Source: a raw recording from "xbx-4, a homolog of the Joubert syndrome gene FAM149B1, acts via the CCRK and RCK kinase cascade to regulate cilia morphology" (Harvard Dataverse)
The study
XBX-4 is the worm homolog of the Joubert syndrome protein FAM149B1. The authors film GFP-tagged XBX-4 in sensory cilia of live worms, wild type or mutant for dyf-18 (which encodes the CCRK kinase), in amphid, AWA and phasmid neurons.

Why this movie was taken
It is one of many recordings collected for kymographs and particle velocities. All recordings were deposited, including those filed as not moving or discarded, so movement should not be assumed. This one shows a wild-type tail, imaged at the phasmid cilia. Grey is XBX-4::GFP, expressed from the xbx-4 promoter (promoter and tag order inferred from the file name); dendrites and tissue autofluorescence may also appear. Single plane, one channel (488 nm), 346 frames about 0.301 s apart (0 to 103.8 s), 0.133 µm per pixel, full field about 68 µm wide. No stimulus is recorded; age, immobilisation and body orientation are unknown. Light smoothing and fixed contrast with gamma 0.5 were applied, without bleach correction; bright spots may clip. The stack was probably motion-aligned, so shifting black edges, jumps or rotations can be artefacts.

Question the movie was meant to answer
Where is XBX-4::GFP in wild-type phasmid cilia, and does any of it move along them, in which direction and how fast?

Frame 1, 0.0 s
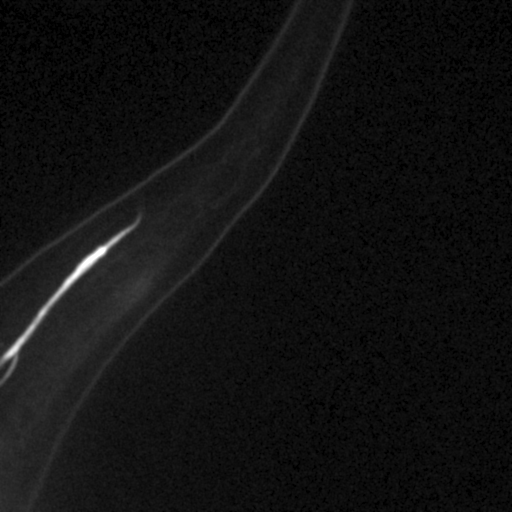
The phasmids are paired sense organs in the worm's tail. On each side, the PHA and PHB neurons send dendrites backward from cell bodies in the lumbar ganglion, and each dendrite ends in a cilium that reaches through a glial channel toward a pore in the cuticle. In worm sensory cilia, kinesin-2 motors carry intraflagellar transport (IFT) trains to the tip and dynein-2 brings them back. Doublet microtubules support the middle segment and singlets the distal segment. DYF-18/CCRK helps regulate this transport in other work, so the movie asks whether XBX-4 stays in place, diffuses or travels with the trains.

Here the body narrows toward the tail tip, so the labelled process runs from anterior dendrite to posterior cilium. XBX-4::GFP already fills a long stretch of it, including probable dendrite, where two strands converge, presumably PHA and PHB. It is most concentrated in a thickened stretch several micrometres long, then drops sharply into a thinner, dimmer process of about 7 µm ending in a hook. The bright stretch may be distal dendrite and ciliary base, or proximal cilium, with overlapping neurons adding signal; without a base marker I can't place the boundary. Clipping there could hide particles, and one frame cannot show transport.

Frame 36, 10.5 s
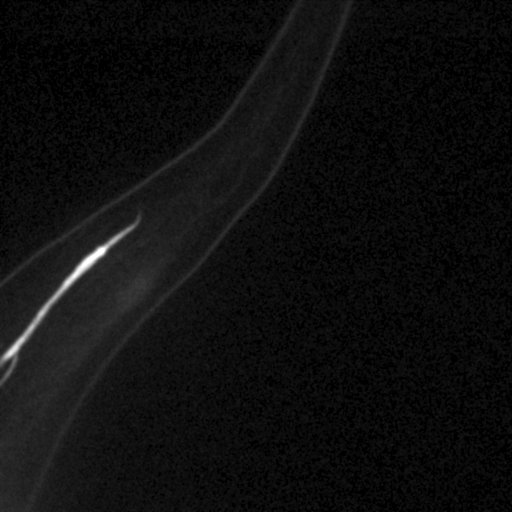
XBX-4 keeps the same distribution along the phasmid process over these ten seconds. The protein stays concentrated in the thickened stretch, the step down into the thinner posterior process stays in place, and that process remains labelled to its hooked end. No separate spot can be followed along it, and any overall dimming is slight enough to be bleaching.

This steadiness does not mean the molecules are still. In other worm cilia, IFT trains move outward at roughly 0.7 µm/s in the middle segment and faster in the distal one, so a train could cover the 7 µm thin process in about ten seconds or less. Balanced outward and return traffic would leave the profile unchanged, as would a bound pool or fast diffusion. The persistent step argues against XBX-4 spreading evenly through the process, though a change in the process's thickness or overlap of PHA and PHB could also produce it.

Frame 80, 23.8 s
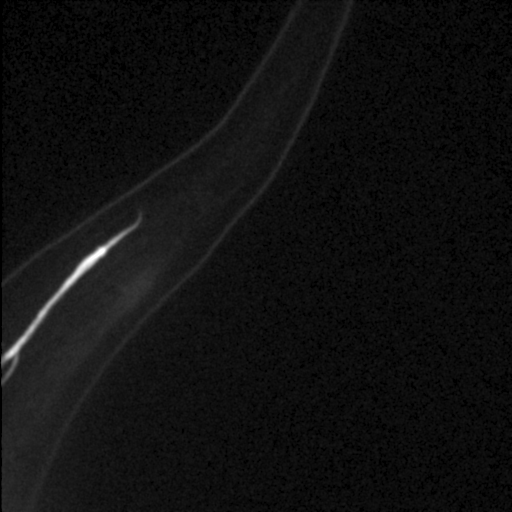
XBX-4 now shows faint outward movement along the thin posterior process, although its overall distribution is held for another 13 seconds. Across every recorded frame of this interval, small rises and falls in brightness reach points nearer the hook slightly later than points nearer the knob, as they would if carried toward the tip at roughly 1.2-1.3 µm/s. No comparable inward pattern appears, and no single train stands out against the steady label. That direction and speed suit XBX-4 riding outward IFT trains, though no train component is labelled here.

The protein stays concentrated in the thickened stretch, which ends posteriorly in the same small knob, and the process beyond keeps its length and hooked end. Both parts have lost about a sixth of their starting signal, which fits bleaching. So the moving part is small beside the resident pool, and whatever goes out must be roughly matched by return or loss.

The thin process is close to the usual length of a phasmid cilium, about 7 µm, so the knob may mark the ciliary base and the thickening distal dendrite. That remains a guess without a base marker.

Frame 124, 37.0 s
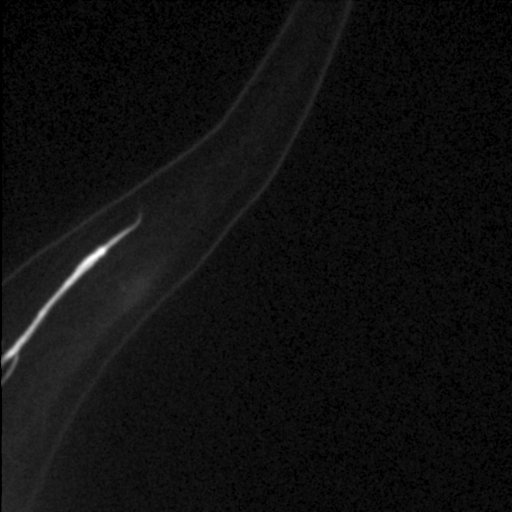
XBX-4 keeps its distribution through 37 s, and the outward pattern seen in the preceding seconds is too weak to separate from chance in this stretch. The protein remains most concentrated in the thickened stretch up to the knob, the thin posterior process stays labelled to its hooked end, and the two presumed PHA and PHB strands still converge anteriorly. Neither the knob nor the tip gains signal; the thin process and the thickened stretch have each lost about a quarter of theirs.

This lapse need not mean that transport has stopped. Trains that carry few XBX-4 molecules, or that follow each other closely, would make little contrast over the resident label. The lack of build-up at the tip adds a constraint: if XBX-4 is being carried outward, its return or loss must roughly match delivery, or the flux must be small. A diffusing return would leave no slanted track of its own, so the missing inward tracks do not show that the protein stays at the tip.

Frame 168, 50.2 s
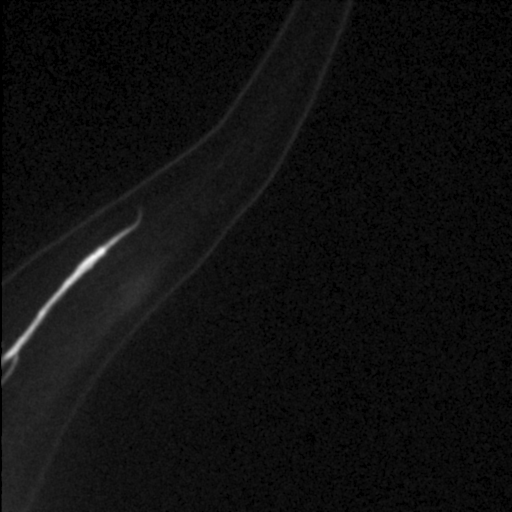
XBX-4 is again carried outward along the thin process between 37 and 50 s. Small brightness changes travel from the knob toward the hook at a little over 1 µm/s across successive frames, with no detectable inward counterpart. The label itself still peaks in the thickened stretch, drops at the knob and reaches the hook, so this traffic is a small addition to a resident pool.

The dimming is now uneven. Since the start, the thin process has lost nearly 40% of its signal and the thickened stretch about a quarter, but the dendrite further forward less than a tenth. Bleaching probably accounts for much of this, with the dendrite perhaps topped up by unbleached protein from the cell body or brought into better focus; export from the thickening would instead have brightened the thin process.

The drop at the knob has also lasted long enough to matter. A freely diffusing protein of a few µm²/s, a plausible value for cilia, would spread across 7 µm in roughly ten seconds. The step is therefore unlikely to be a passing gradient. It probably reflects binding, restricted entry at the ciliary base, or simply more cell volume and overlapping PHA and PHB processes in front of it.

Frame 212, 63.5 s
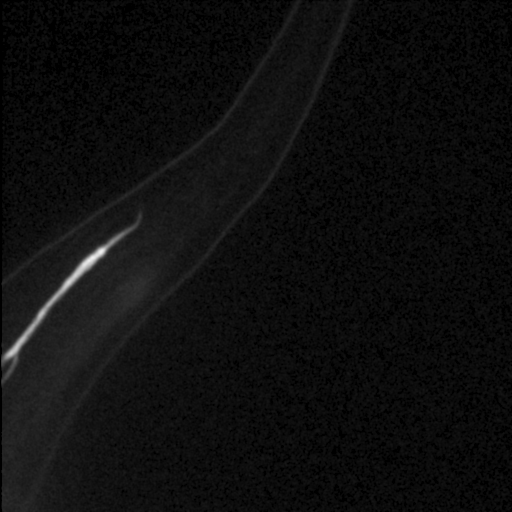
XBX-4 continues to move outward between 50 and 63.5 s: the faint pattern in the thin process again advances from knob to hook at about 1.1 µm/s, while none is detectable in the thickened stretch anterior to the knob. Directed movement that begins at the knob favours the knob as the ciliary base, where IFT trains start, although the stronger label in front of it would also make small packets harder to detect.

The resident distribution is unchanged in shape but fading. The thin process is down to about 55% of its starting signal and the thickened stretch to about 70%, with no gain elsewhere. Bleaching fits if the thin process is thinly supplied with fresh protein; a slight loss of focus there could add to it.

The display matters for reading this by eye: gamma 0.5 compresses brightness ratios, so the true drop at the knob is larger than it looks, and a train adding 10% to the local signal would look only about 5% brighter. This helps explain why no single train can be picked out by eye.

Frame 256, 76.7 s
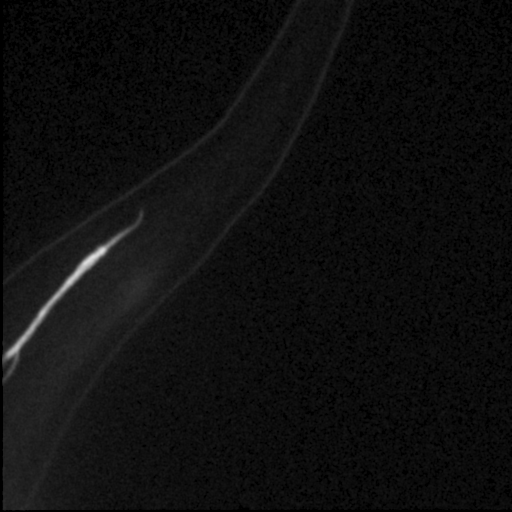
XBX-4 shows its clearest outward movement so far, between 63.5 and 76.7 s: the pattern of small brightness changes advances along the thin process at about 0.9-1.0 µm/s, again without a detectable inward stream. Clearer movement could mean larger or better-spaced trains, or simply less resident signal hiding them, since the thin process is now below half its starting brightness.

The label fades toward the hook, a gradient present throughout the movie. It could mean that less XBX-4 occupies the distal segment, where singlet microtubules replace doublets and the cilium is thinner. Alternatively, the hooked end may curve out of the single focal plane, or one of the overlapping PHA and PHB cilia may leave the plane earlier.

Against the general dimming, the outermost part of the hook brightens by about half near the end of this interval. Delivery of XBX-4 to the tip would do this, but so would a small focus change bringing the curved tip into the plane, and one channel in one plane cannot decide between them.

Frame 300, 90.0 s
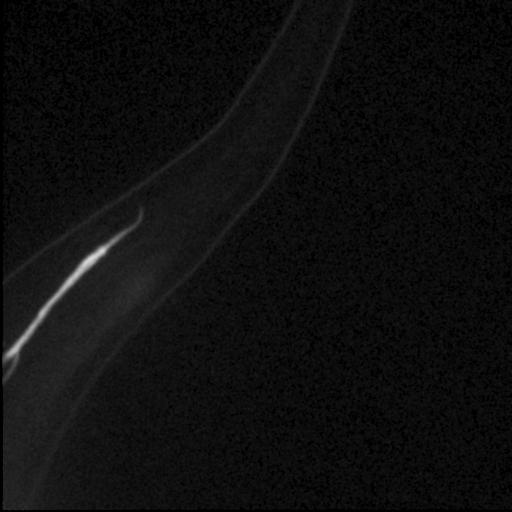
XBX-4 still moves outward along the thin process, between 77 and 90 s, at about 1 µm/s, while the larger pool stays where it was, concentrated up to the knob. The outermost hook stays brighter than in the first minute, although the rest of the thin process has dimmed to a little over 40% of its start. The change has outlasted the hook's earlier flicker. It suits either XBX-4 gathering at the tip or a slow focus shift toward it.

Length helps with the anatomy. The labelled process extends roughly 19 µm anterior to the knob before leaving the field, far longer than a phasmid cilium, so much of this XBX-4 must lie in dendrite whichever side of the knob the ciliary base is on. The protein is therefore not confined to cilia in these neurons, although transgene overexpression could contribute to the dendritic pool. No consistent direction of movement can be established along that dendrite, where weak traffic could be hidden by the strong resident signal.

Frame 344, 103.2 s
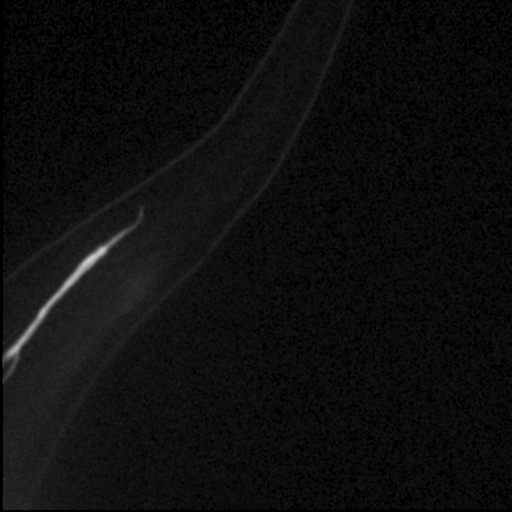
XBX-4 ends the movie distributed much as it began, concentrated in the thickened stretch up to the knob and weaker through the thin process, with outward movement at about 1 µm/s still present in these last 13 seconds. The outermost hook stays clearly brighter than in the first minute.

The hook turns toward the nearer body edge but its visible label stops about 2-3 µm short of it. Since phasmid pores open on the tail's sides, the cilium may continue out of this plane toward its pore, so the true tip may not be in view.

Over 103 s, then, a large resident XBX-4 pool coexists with a small outward-moving fraction, whose changes amount to a few percent of the local signal. Its speed is about 0.7 µm/s in the first 2-3 µm beyond the knob and 1.1-1.2 µm/s further out. IFT in phasmid cilia likewise speeds up, from about 0.5 µm/s near the transition zone to more than 1 µm/s (PMC9300729), so XBX-4 probably rides outward trains, and the knob probably lies at or near the ciliary base. Inward trains are not detected. The protein may return by diffusion, or on trains carrying too little to see.

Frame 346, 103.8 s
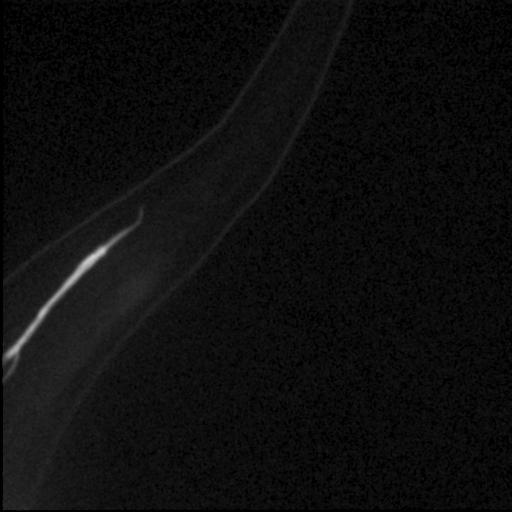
XBX-4 does not visibly redistribute in these last 0.6 s. The protein stays concentrated up to the knob and weaker along the thin posterior process to the hook.

So short an interval says little about transport by itself. At 0.7-1.2 µm/s a train would advance only 0.4-0.7 µm, about the blurred width of the process. The outward movement emerges only when many successive frames are compared.

The drop at the knob still has no single explanation. Free diffusion alone could keep it only if it reflects greater cell volume or overlapping PHA and PHB processes; a true concentration difference would need binding, a barrier at the ciliary base or active transport. Outward transport is present beyond the knob, but it carries so little of the label that it probably does not set the step alone.

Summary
PHA and PHB are phasmid sensory neurons whose dendrites run backward in the tail and end in cilia. In other work on worm cilia, kinesin-2 carries IFT trains to the tip and dynein-2 returns them, while the ciliary base limits entry. XBX-4 could be bound, diffuse or ride these trains.

At 0 s, XBX-4 already occupied probable dendrite, where two strands converge, and was most concentrated in a thickened stretch ending at a knob. Beyond it, a weaker label, about a third as strong, continued for about 7 µm, probably through the cilia, to a hook. This arrangement held to 103.8 s. Beneath it, a faint pattern moved outward through the probable cilia from knob to hook, clear from about 11-24 s and again from 37 s to the end, and strongest around 64-77 s. The thin process lost about 60% of its signal, the thickened stretch about half and the middle of the dendrite about a fifth; bleaching probably explains most of this, with focus or fresh protein making it uneven. Only the outermost hook brightened, from about 70 s. A resident pool, bound or diffusing, with a small transported fraction fits best.

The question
This movie largely answers it. For location, XBX-4 lies along probable dendrite, strongest just anterior to the knob, and more weakly in the probable cilia to the hook. Without a base or axoneme marker the dendrite-cilium boundary is inferred, and overlapping PHA and PHB cannot be separated.

For movement, a small part of the signal travels outward, toward the tip, at about 0.7 µm/s in the first 2-3 µm beyond the knob and 1.1-1.2 µm/s further out. Published phasmid IFT rises similarly, from about 0.5 to more than 1 µm/s (PMC9300729). The movement is absent beside the process and undetected in the thickened stretch, and two other wild-type phasmid recordings also show outward movement, at about 0.5-0.8 µm/s. These are average speeds: single trains are barely above the noise, so their number is unknown. The moving changes amount to only a few percent of the local label. Inward movement was not detected, although inward trains carrying as much as the outward ones should have been; weaker ones, or return by diffusion, remain possible. No train component is labelled, so riding IFT is an inference from direction and speed.

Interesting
1. XBX-4 moves outward and speeds up along the probable cilium. In other work kinesin-II and OSM-3 share the middle segment and OSM-3 alone drives the faster distal one, so the same hand-over may carry XBX-4. I am confident of direction and approximate speed, less so of the carrier. Two-colour imaging with an IFT protein, and kinesin mutants, would test this.

2. XBX-4 is abundant well anterior to the probable cilia and drops sharply at the knob. It could have a dendritic role or await entry, or overexpression could have spilled over; the step could mark a barrier, binding, or merely volume and overlap. Endogenous tagging with a base marker and a soluble fluorophore, and photobleaching on either side, would separate these.

3. The outermost hook brightens by half or more from about 70 s while everything else dims, and its visible end advances only about 0.3-0.4 µm. Focus drift could explain it; outward delivery of XBX-4 could too, since outward movement is clearest around then. Z-stacks with a membrane or axoneme marker would distinguish them.

